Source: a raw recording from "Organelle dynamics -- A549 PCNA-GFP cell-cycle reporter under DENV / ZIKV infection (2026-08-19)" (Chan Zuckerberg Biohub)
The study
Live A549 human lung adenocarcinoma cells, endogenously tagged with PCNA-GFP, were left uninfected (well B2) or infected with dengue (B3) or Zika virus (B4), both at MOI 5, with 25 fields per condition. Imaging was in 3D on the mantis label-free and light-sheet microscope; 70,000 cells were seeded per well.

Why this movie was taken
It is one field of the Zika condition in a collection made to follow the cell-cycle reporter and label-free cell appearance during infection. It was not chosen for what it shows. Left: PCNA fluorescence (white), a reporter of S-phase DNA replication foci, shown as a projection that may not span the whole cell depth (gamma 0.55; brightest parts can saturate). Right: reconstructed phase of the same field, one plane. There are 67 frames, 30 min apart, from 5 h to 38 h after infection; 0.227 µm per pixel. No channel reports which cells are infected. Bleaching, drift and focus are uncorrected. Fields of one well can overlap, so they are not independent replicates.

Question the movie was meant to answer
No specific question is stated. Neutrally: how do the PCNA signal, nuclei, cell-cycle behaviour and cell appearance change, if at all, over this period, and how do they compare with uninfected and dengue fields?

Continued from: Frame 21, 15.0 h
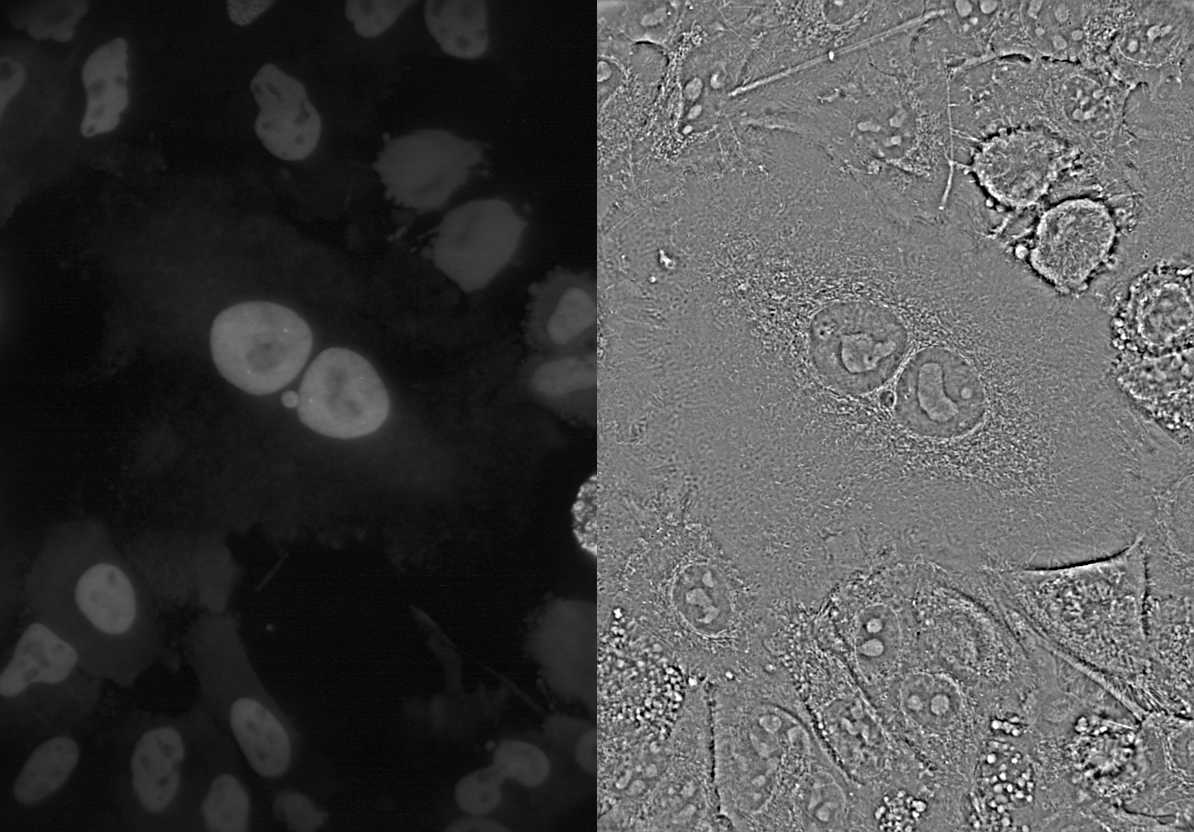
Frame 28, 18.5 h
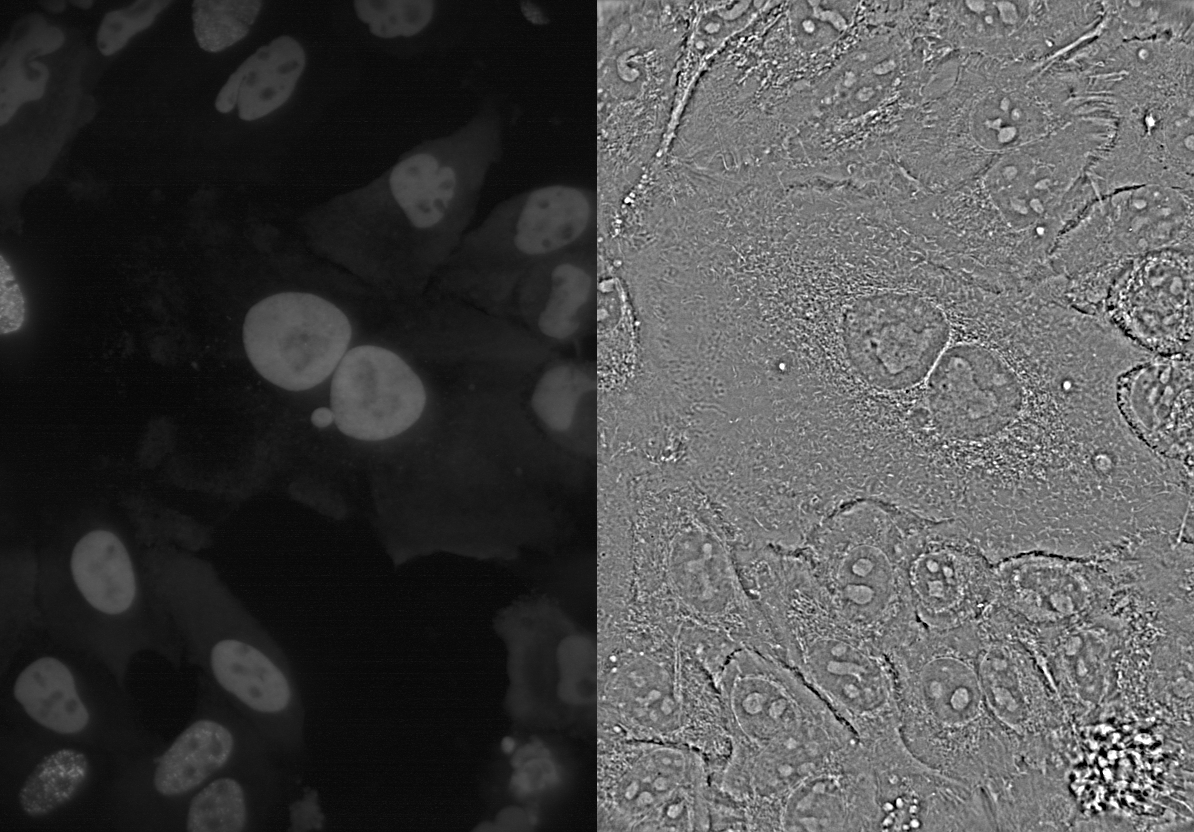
A new round of DNA replication begins in the lower-left group, whose cells can be followed from mitoses near 12 h. Three nuclei that were diffuse at 18.0 h acquire scattered PCNA foci by 18.5 h, two of them probably the bottom cell's daughters, so clamp loading follows about 6–7 h of G1. An upper-right cell starts earlier: its nucleus is diffuse at 15.5 h and full of foci by 16.0 h. At the right edge another cell finishes S phase abruptly: its intense coarse foci persist at 15.5 h but give way to diffuse PCNA with a few points by 16.0 h.

The upper daughters spread and refill their nuclei with PCNA by 15.5 h, then settle into probable G1 with re-formed nucleoli. Two lower cells without detectable PCNA also divide by 16.0 h and respread.

The lower-right cell with the bilobed nucleus probably dies. It contracts at 18.0 h, and by 18.5 h it is a granular mass with dim, fragmented PCNA. Imperfect mitosis or infection could contribute; neither is established. The binucleate cell stays outside S phase, though its nucleoli look less distinct, perhaps because of focus.

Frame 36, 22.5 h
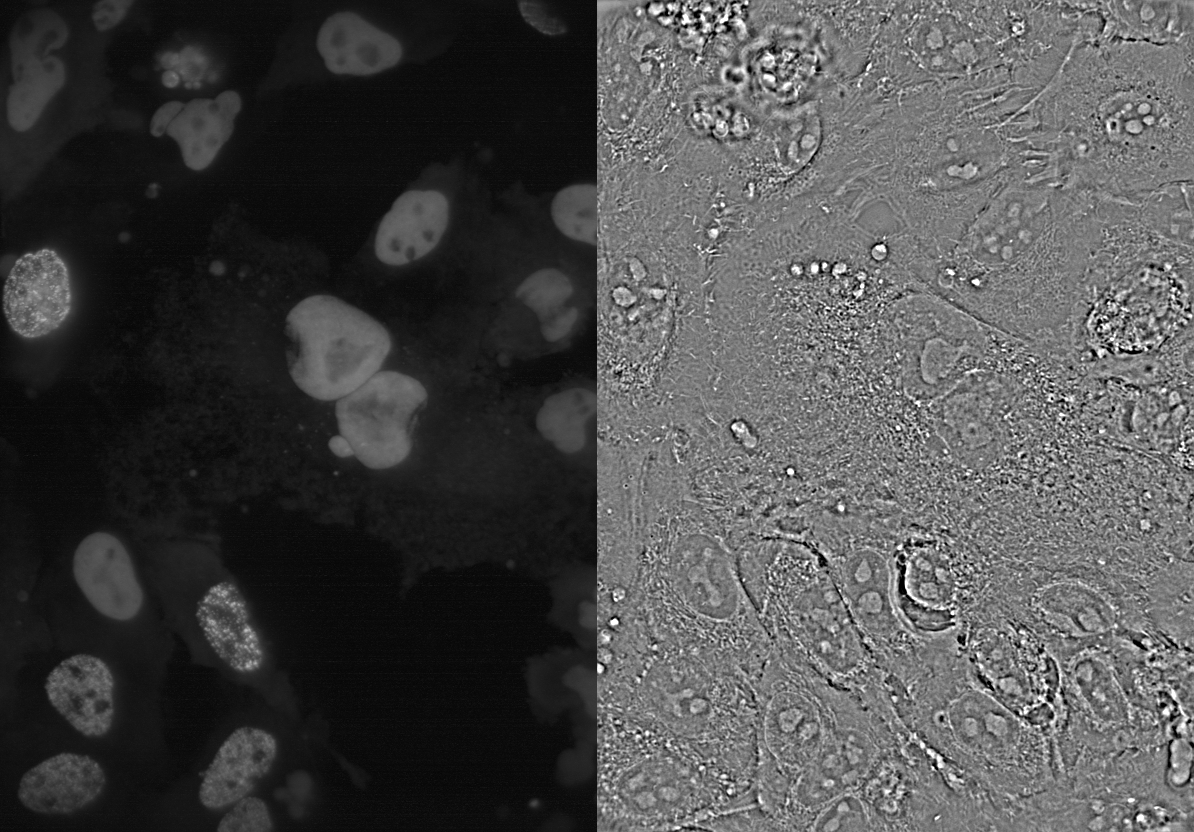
The giant binucleate cell changes shape internally without starting replication. From 20.5 h, both nuclei develop notches on their outward-facing sides, which deepen until they are kidney-shaped, while PCNA stays diffuse. Something in the cytoplasm is probably pressing into them. In other work, Zika gathers ER into one large compartment beside the nucleus, which becomes bean-shaped by 24 h (PMC8699624), but no viral marker shows that here, and stress or contractility in an arrested cell could do the same.

The lower-left S-phase entry is confirmed: foci persist, multiply and become finer. Two more nuclei join abruptly. A few spots at 20.0 h become dense, contrasted foci by 20.5 h in one, and the other does the same between 22.0 and 22.5 h as it narrows. This bright start seems to be how early S phase looks in these cells; uninfected nuclei in the same dataset begin the same way, so damage need not be invoked.

At the top, a cell that had been replicating since about 15.5 h contracts around 21 h, its foci by then faint. Its nucleus is in fragments by 21.5 h and it is granular debris by 22.0–22.5 h, probably dead; its neighbour's nucleus becomes angular. Replication thus continues alongside growing signs of damage.

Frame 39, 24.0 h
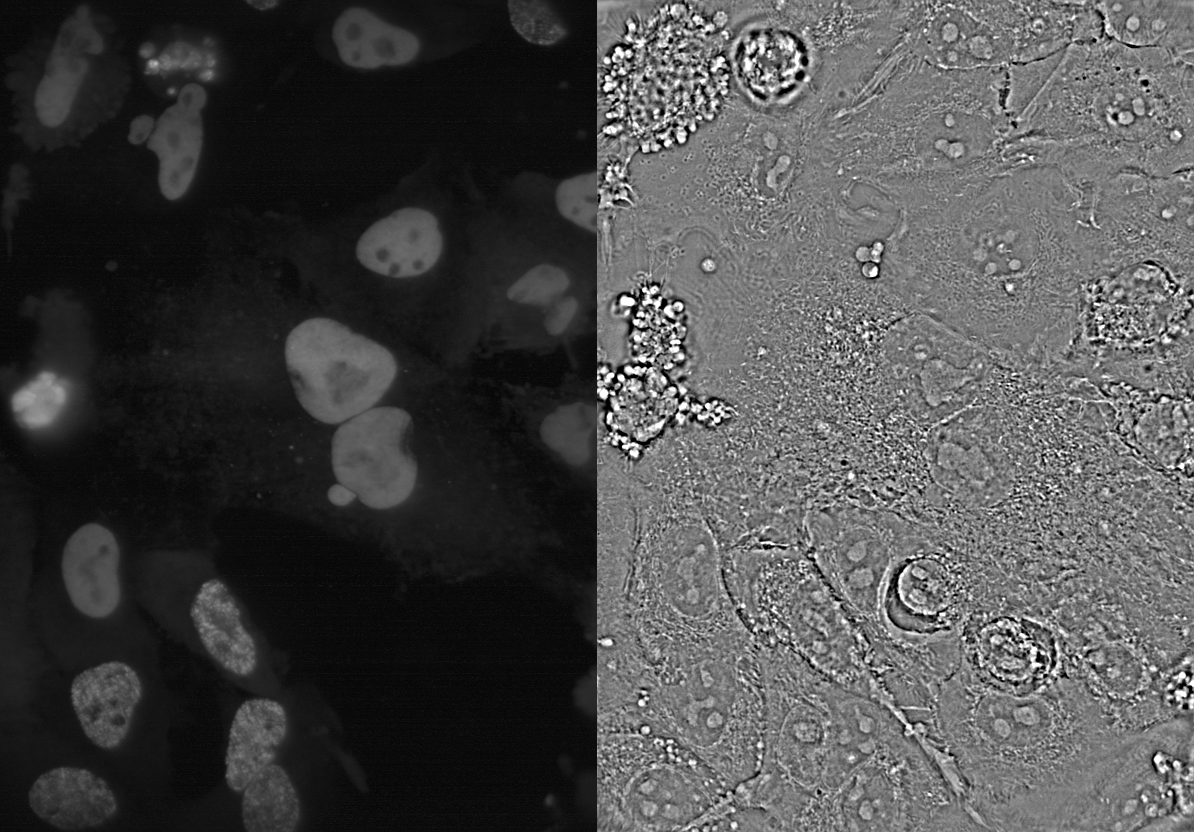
A second cell now dies in the middle of DNA replication. The left-edge nucleus still carries abundant PCNA foci at 23.0 h. By 23.5 h it has collapsed into a small, bright, lobed mass while its cytoplasm blebs violently, and by 24.0 h the nucleus is more compact still. Shrinkage, chromatin condensation and blebbing within 30 min suggest apoptosis, and the brightness probably reflects PCNA concentrated by collapse rather than more replication. The upper-left cell, never in S phase here, follows at 24.0 h: blebs cover its surface and PCNA appears in its ragged cytoplasm, perhaps leaking from a failing nucleus. Death is therefore not confined to replicating cells; Zika is a plausible cause, but infection is unmarked.

The narrow lower-left nucleus continues its S phase, its foci becoming finer and less contrasted as its neighbours' did after entry. Those neighbours keep replicating. The binucleate cell stays diffuse, and its notches show no clear further deepening, so the indenting force is not steadily growing.

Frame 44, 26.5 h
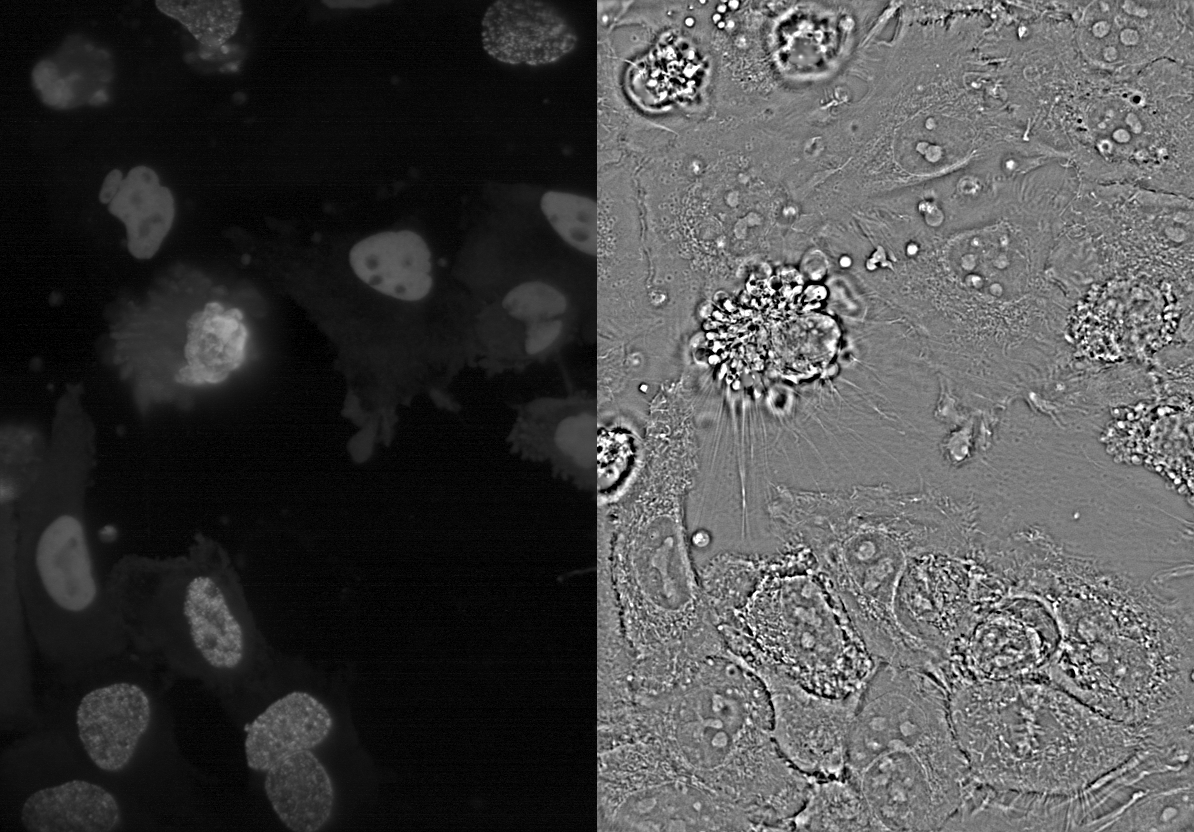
The giant binucleate cell, outside S phase since the start, now dies, probably by apoptosis. Its nuclei change little until 25.5 h. By 26.0 h its left side pulls in, leaving radial retraction fibres, and both nuclei acquire scalloped, pitted edges. By 26.5 h the whole cell has collapsed into a blebbing mass around crumpled, bright nuclear material, opening a wide gap. In other apoptotic cells, caspase-cleaved ROCK1 drives forceful contraction and blebbing (PMC8087448), and similar forces may have crumpled these nuclei; the brightness probably reflects compacted PCNA. The earlier notches may have signalled stress, but neither they nor this death proves Zika infection.

The left-edge dying cell goes further: its bright nuclear PCNA persists to 25.0 h, then by 25.5 h becomes dim throughout a rounded body, suggesting loss of the nuclear barrier and escape or degradation of the protein.

Death here remains cell by cell. The lower-left nuclei keep replicating, still full of foci, and a flat cell without detectable PCNA-GFP has reached metaphase by 26.5 h, its chromosomes aligned in a plate. The upper-left lobed nucleus survives with diffuse PCNA.

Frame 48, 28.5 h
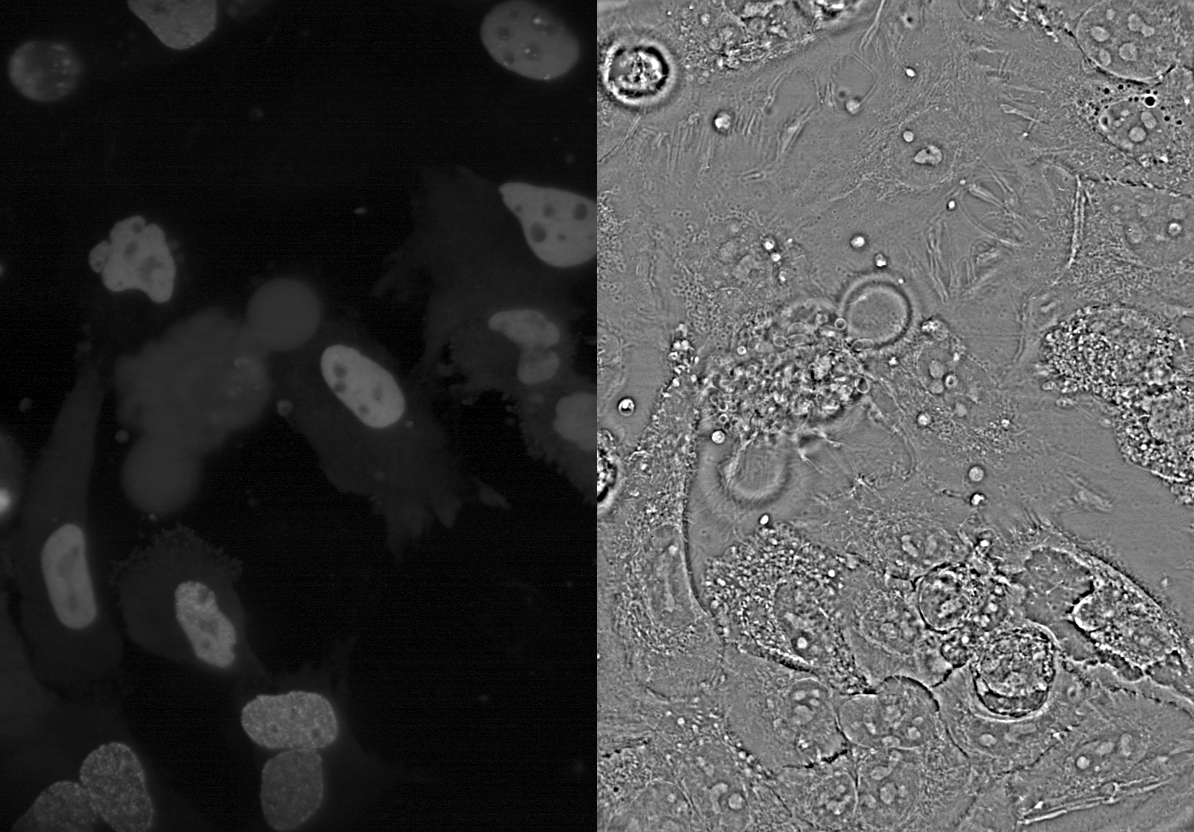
The giant binucleate cell now moves from contractile, probably apoptotic, blebbing to swelling and loss of its nuclear barrier. By 27.0 h the small blebs have subsided and the crumpled nuclear material has rounded into one large mass and a small one; through 28.0 h the cell swells smooth while the large mass keeps its PCNA. By 28.5 h that contrast is gone, and PCNA fills the cell body and two smooth balloons at similar dim levels. The nucleus has probably become permeable, releasing PCNA into cytosol that bulges through a weakened cortex. This resembles secondary necrosis, though another lytic death is possible; PCNA in the balloons argues against complete rupture yet.

The upper-right cell finishes S phase normally: its foci become coarser and brighter by 28.0 h, then only a few points remain over diffuse PCNA at 28.5 h. The lower-left group still replicates, though the narrow nucleus's foci fade from 28.0 h, and the untagged metaphase cell has formed two flat daughters by 27.5 h. The surviving upper-left nucleus becomes more scalloped, suggesting mechanical or cytoskeletal stress, but its PCNA stays contained. Dying cells thus sit beside cells completing replication and division, with infection still unmarked in all of them.

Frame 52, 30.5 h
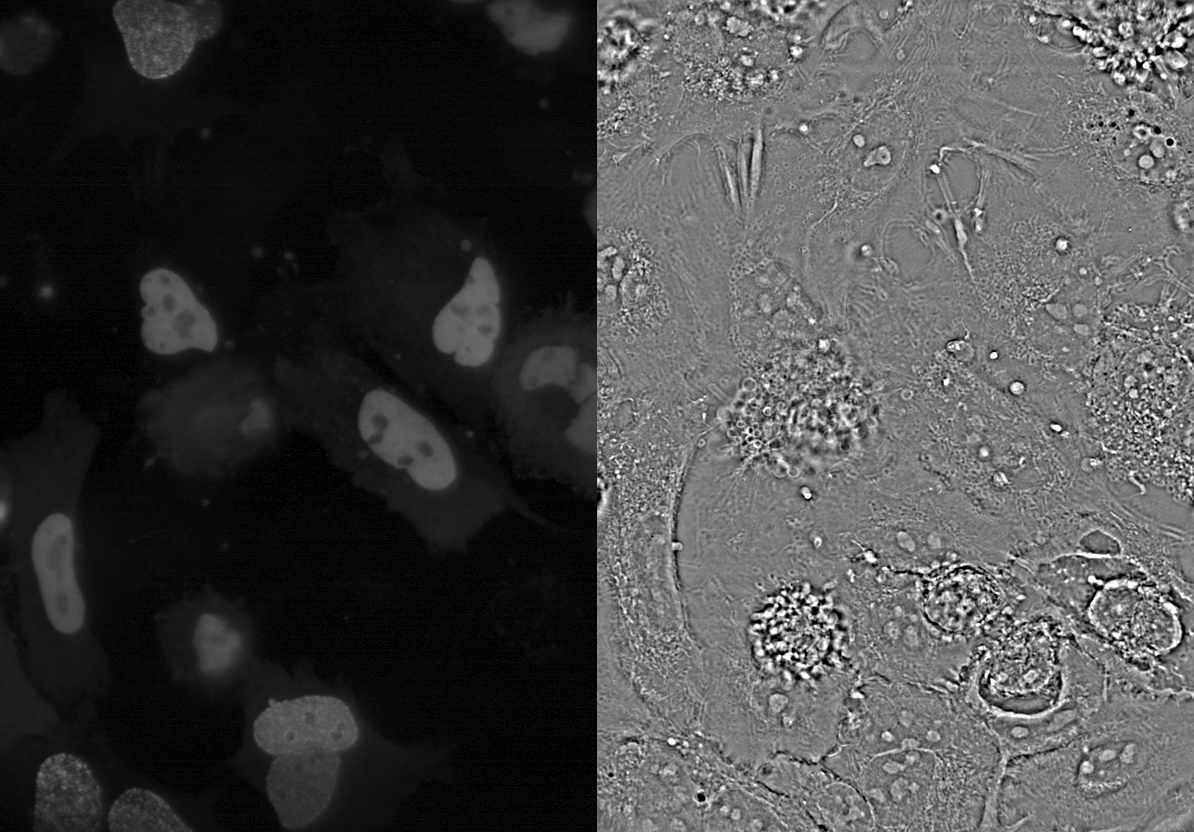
The giant binucleate cell now bursts, completing its change from blebbing to lytic death. Its two PCNA-filled balloons keep enlarging through 29.5 h, but by then they have lost most of their PCNA, and by 30.0 h they are gone, leaving a dimmer granular body with one small bright remnant. The membrane probably became leaky by 29.5 h and then gave way, releasing soluble PCNA while some protein stays trapped in compacted nuclear material.

Two more cells collapse between 30.0 and 30.5 h. The lower cell with the mottled, lobed nucleus, which had entered S phase at 22.0–22.5 h and whose foci had been fading, becomes a rounded, blebbing mass around compact PCNA, and the upper-right cell that recently finished S phase blebs around an irregular nucleus. Retained nuclear PCNA favours apoptosis over mitosis in both, so finishing replication does not protect a cell.

The central and right nuclei develop notches, as the binucleate cell's did before it died. The upper-left nucleus instead becomes smoother, so such deformation can partly reverse. The top nucleus gains clearer foci and the lower-left pair keeps theirs: replication persists among dying cells, whose infection status remains unknown.

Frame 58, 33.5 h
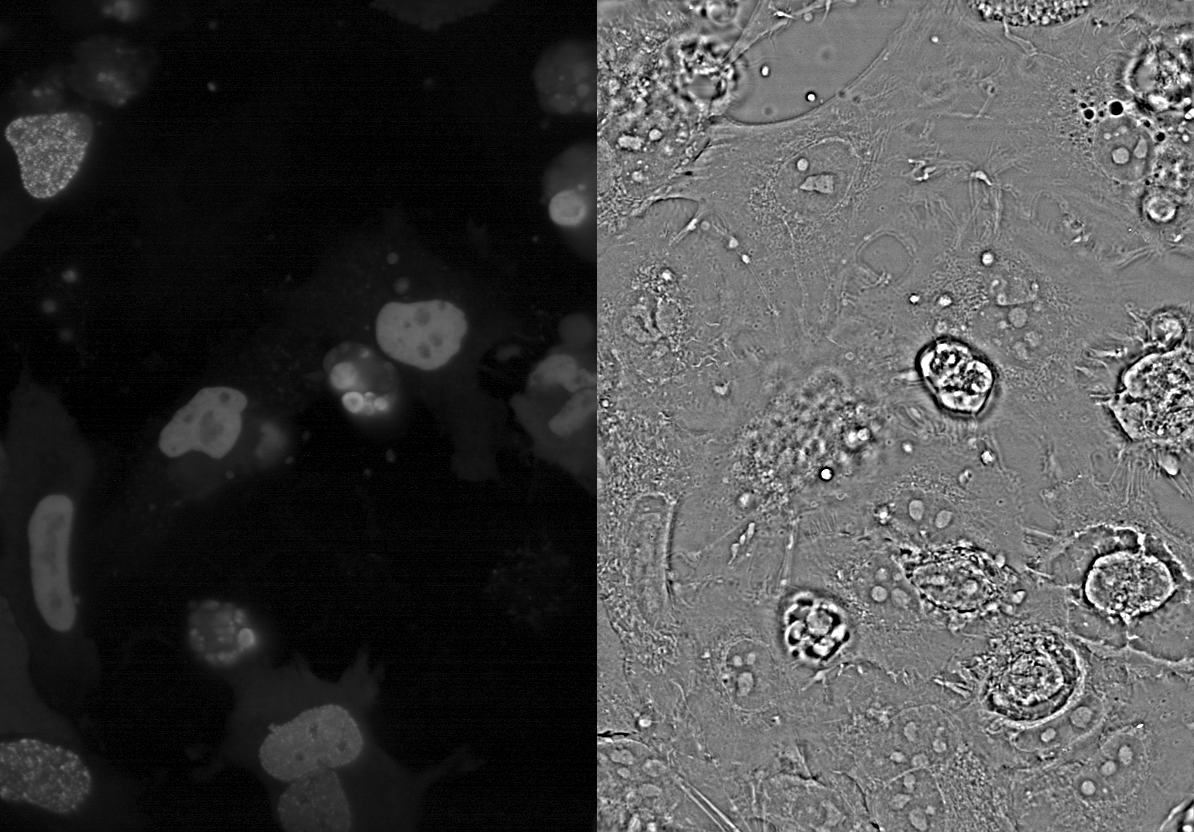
Apoptosis now dismantles whole nuclei. The central cell still has a smooth, oval nucleus with diffuse PCNA at 31.0 h. By 31.5 h the cell is a blebbing mass and its nucleus has broken into several bright, rounded PCNA bodies. These spread apart by 32.5 h, then the remains contract, spiky at 33.0 h and a compact ball by 33.5 h. Nuclear fragmentation within 30 min, with PCNA held in discrete bodies, strongly suggests caspase-driven death. The lower dying cell fragments more slowly, its PCNA mass dividing into small bodies from about 32.5 h. The right-edge cell, spread at 33.0 h, contracts on retraction fibres by 33.5 h with its lobed nuclear PCNA retained, so it is probably dying too.

Nuclear notching now looks a poor predictor of death: the smooth nucleus was lost, while the left-central one buds lobes at 31.5–32.0 h, then smooths, and the angular right one rounds up. The top nucleus moves deeper into S phase with brighter, more contrasted foci, and a lower-left nucleus keeps replicating.

